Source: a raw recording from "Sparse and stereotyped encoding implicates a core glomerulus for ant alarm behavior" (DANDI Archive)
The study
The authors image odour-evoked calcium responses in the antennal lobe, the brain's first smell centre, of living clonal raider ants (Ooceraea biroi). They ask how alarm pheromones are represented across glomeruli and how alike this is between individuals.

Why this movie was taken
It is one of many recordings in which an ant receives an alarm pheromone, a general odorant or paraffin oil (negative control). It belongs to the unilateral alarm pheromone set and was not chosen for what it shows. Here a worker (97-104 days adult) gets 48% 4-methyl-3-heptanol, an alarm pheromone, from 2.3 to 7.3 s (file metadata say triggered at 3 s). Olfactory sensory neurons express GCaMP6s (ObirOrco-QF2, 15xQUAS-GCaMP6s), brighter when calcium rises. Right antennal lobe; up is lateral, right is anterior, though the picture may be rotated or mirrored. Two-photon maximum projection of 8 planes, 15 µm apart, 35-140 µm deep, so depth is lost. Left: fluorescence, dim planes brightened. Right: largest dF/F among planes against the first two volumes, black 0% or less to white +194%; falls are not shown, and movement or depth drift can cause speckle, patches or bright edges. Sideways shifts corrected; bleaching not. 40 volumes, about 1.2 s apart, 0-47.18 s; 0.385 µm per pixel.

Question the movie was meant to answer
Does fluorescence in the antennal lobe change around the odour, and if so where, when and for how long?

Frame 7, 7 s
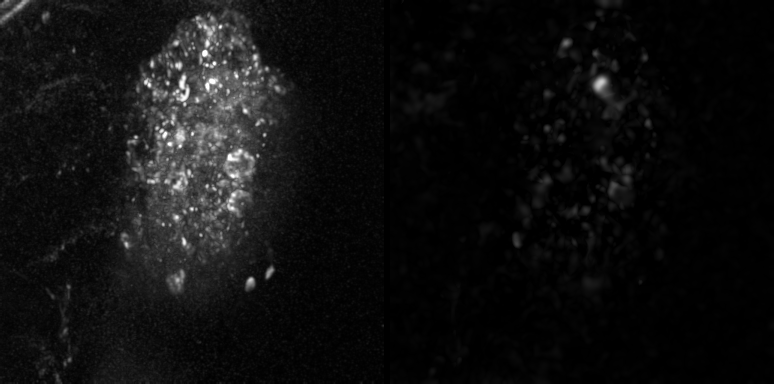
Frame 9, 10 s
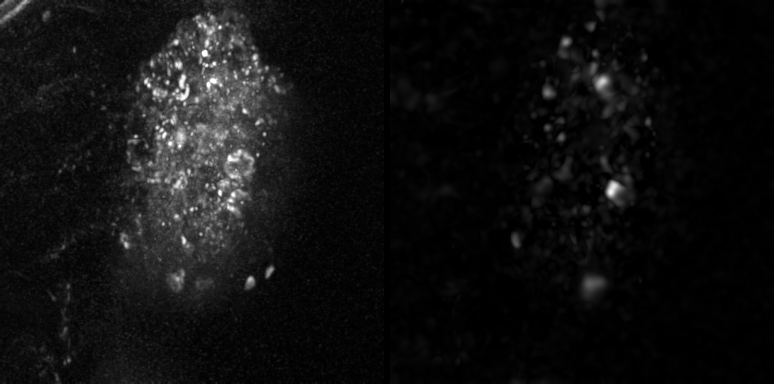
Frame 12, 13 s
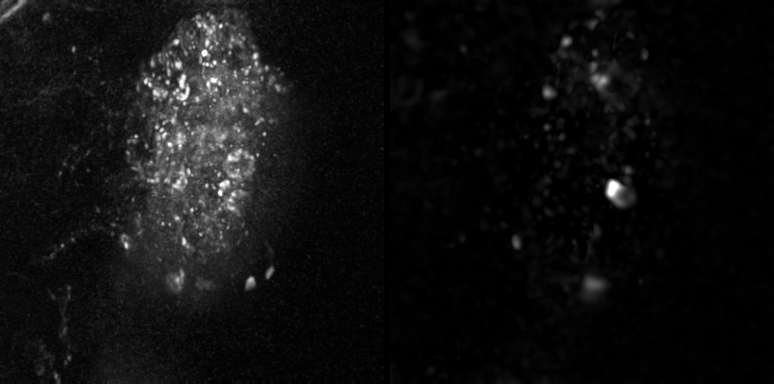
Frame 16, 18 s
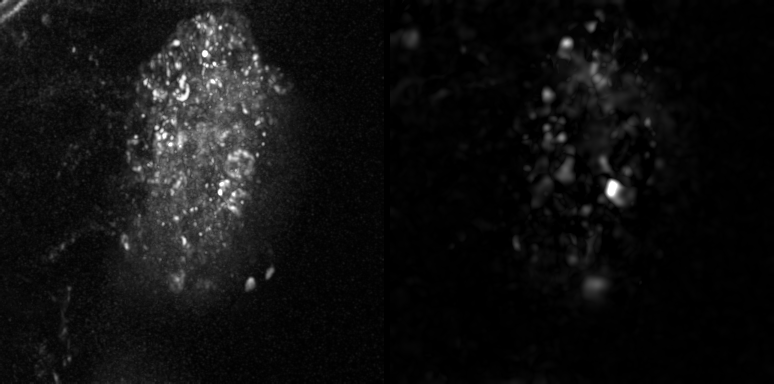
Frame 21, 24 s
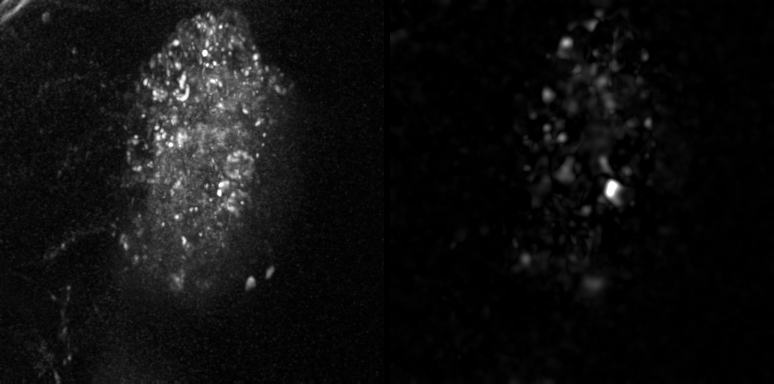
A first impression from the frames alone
Two alarm-pheromone inputs start together but clear at very different speeds, one lasting about 40 s after a 5 s pulse. Seen: both patches appear at 7 s and climb by 10 s. The medial patch levels off early, is clearly fading by 24 s and is near rest by 42 s. The core is still visible at 45-47 s. Known: GCaMP6s decay takes seconds at most, so the sensor alone cannot explain the core. Inference: the same vapour reaches both receptor types, so receptor sensitivity to residual odour, slow deactivation, odorant retention in the sensillum or different presynaptic inhibition could set the duration. A long-lived channel could keep an alarm signal present after the plume has gone. My earlier notes say the pattern recurs in another recording of this ant.

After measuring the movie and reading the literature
Two alarm-smell spots fade at different speeds
After a five-second puff of alarm scent, two spots in an ant's smell centre light up together and then fade over tens of seconds, one about half as fast as the other in all four recordings checked (from two ants), for a reason that these recordings cannot show.

First, the limits. No vapour record, concentration series, paraffin-oil trial or single-plane stack was available, so the cause of the difference is untested, and one measurement speaks against its size: in this ant, unclipped core pixels matched to the medial patch for displayed amplitude fade at about the same rate. The movie is also a maximum projection with clipped, damped dF/F, so projection or depth drift could contribute.

What is seen is nevertheless consistent. Core and medial patches rise together within one 1.2 s volume and outlast the 5 s pulse by tens of seconds. In the main movie 41% of the core's peak and 20% of the medial patch's remain at the end, with raw time constants of 30±2 and 19±1 s. The same order holds in 4 of 4 trials of this odour, from two ants; two of the movies show one brain. Sideways drift was negligible.

I then tested whether display and baseline loss could produce it. A simple baseline correction made this ant's two channels equal. That test was misleading: the right panel damps dim pixels, about two-fold at the medial patch, and on synthetic traces the same formula turns a true 30 s decay into 46 s. Using the left panel, with ever-clipped pixels removed and local baseline divided out, the core remained slower in all four trials: 38 vs 20, 32 vs 18, 40 vs 19 and 30 vs 16 s. The order held for all three annulus sizes, though the last two core fits are loose. In the synthetic test, equal decays of a strong and a weak signal gave raw values only about 2 s apart for a true 30 s.

Specificity has thin support: one trial of another alarm compound in the same ant shows no matching step in the left panel, although the right panel wanders to about +40% at both places.

A lingering 48% odour read for longer by a more strongly driven, perhaps saturated glomerulus is the simplest cause; slow receptor shut-off, weak presynaptic inhibition or retention in one sensillum type remain open (inference). Odorant clearance sets response length in flies, and fly receptor axons also give prolonged responses in some glomeruli. The source paper could not be opened. The nearest paper that I opened plots time series for two alarm glomeruli, and in what I read does not compare their decay.

The deciding test is single-plane traces from the raw stacks across all ants, with several concentrations and a photoionisation record.

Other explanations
1. Intrinsic difference (slow receptor deactivation, weaker presynaptic inhibition, or local odorant retention in one sensillum type). For: same order in 4 of 4 trials, 2 ants. Against: nothing here separates it from a sensitivity difference. About 0.25.
2. Clipping, damping and baseline loss make equal decays look different. For: the right-panel core is clipped; background falls 14-21% in this movie and 13-29% over the four; amplitude-matched unclipped pixels agree in this ant; undamped correction equalises this ant's two trials, 52/50 and 39/38 s. Against: that correction over-corrects damped signals; left-panel unclipped pixels with correction keep the gap in 4 of 4 trials. About 0.15.
3. Depth drift or max projection swapping tissue between 15 µm planes. For: baseline correlation drops to 0.5-0.6 in the main movie and the skirt beside the core fades to zero. Against: same order in the steadier rec_16000845 (still 0.77 at the end) and in a second ant. About 0.15. Needs the raw single planes, which are not available here.
4. GCaMP6s kinetics alone. Tails of 16-60 s far exceed its usual decay (established knowledge). Below 0.05.

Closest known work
PMC11265976 (opened), nearest: same species, sensor, odour and concentration, with time series of two alarm glomeruli. Left as new: the explicit within-trial comparison of decay between two co-starting glomeruli for 4-methyl-3-heptanol, if the unread source paper does not have it.
PMC5960692 (opened): fly receptor-axon calcium outlasts the odour, classed as on, off and prolonged across glomeruli. Differs: fly, weaker odours, measured near-rectangular pulses.
PMC3414785 (opened): without Esterase-6, fly receptor neurons keep firing after cVA. Shows odorant clearance can set duration. Differs: mutant, short stimuli, spikes.
PMC9028461 (opened): review; binding-protein and enzyme mutants prolong responses.
PMC3499765 (opened): fly response dynamics depend on receptor type, with pulses of 10-2000 ms.
PMC9941220 (opened): clonal raider ant alarm behaviour to the same compound, no neural imaging.

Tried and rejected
My earlier view that baseline loss removes the difference in this ant is withdrawn: the right panel damps dim pixels (medial factor about 0.5), and the formula over-corrects such signals. Half-time maps were dropped because the slowest pixels sit at or near the display ceiling. A whole-lobe correction gave mixed results and was superseded by local annuli: right panel 41 vs 44, 31 vs 28, 47 vs 28, 32 vs 24 s; left panel 41 vs 20, 24 vs 16, 45 vs 20, 33 vs 17 s. The upper patch (x 212, y 83; on at 3.6 s) is missing from this ant's other trial of the same odour and comes with whole-lobe speckle, so it was not used. The late patch in rec_16000845 barely shows in the left panel and was dropped. Not possible here: single-plane traces, paraffin-oil trials, vapour measurement.

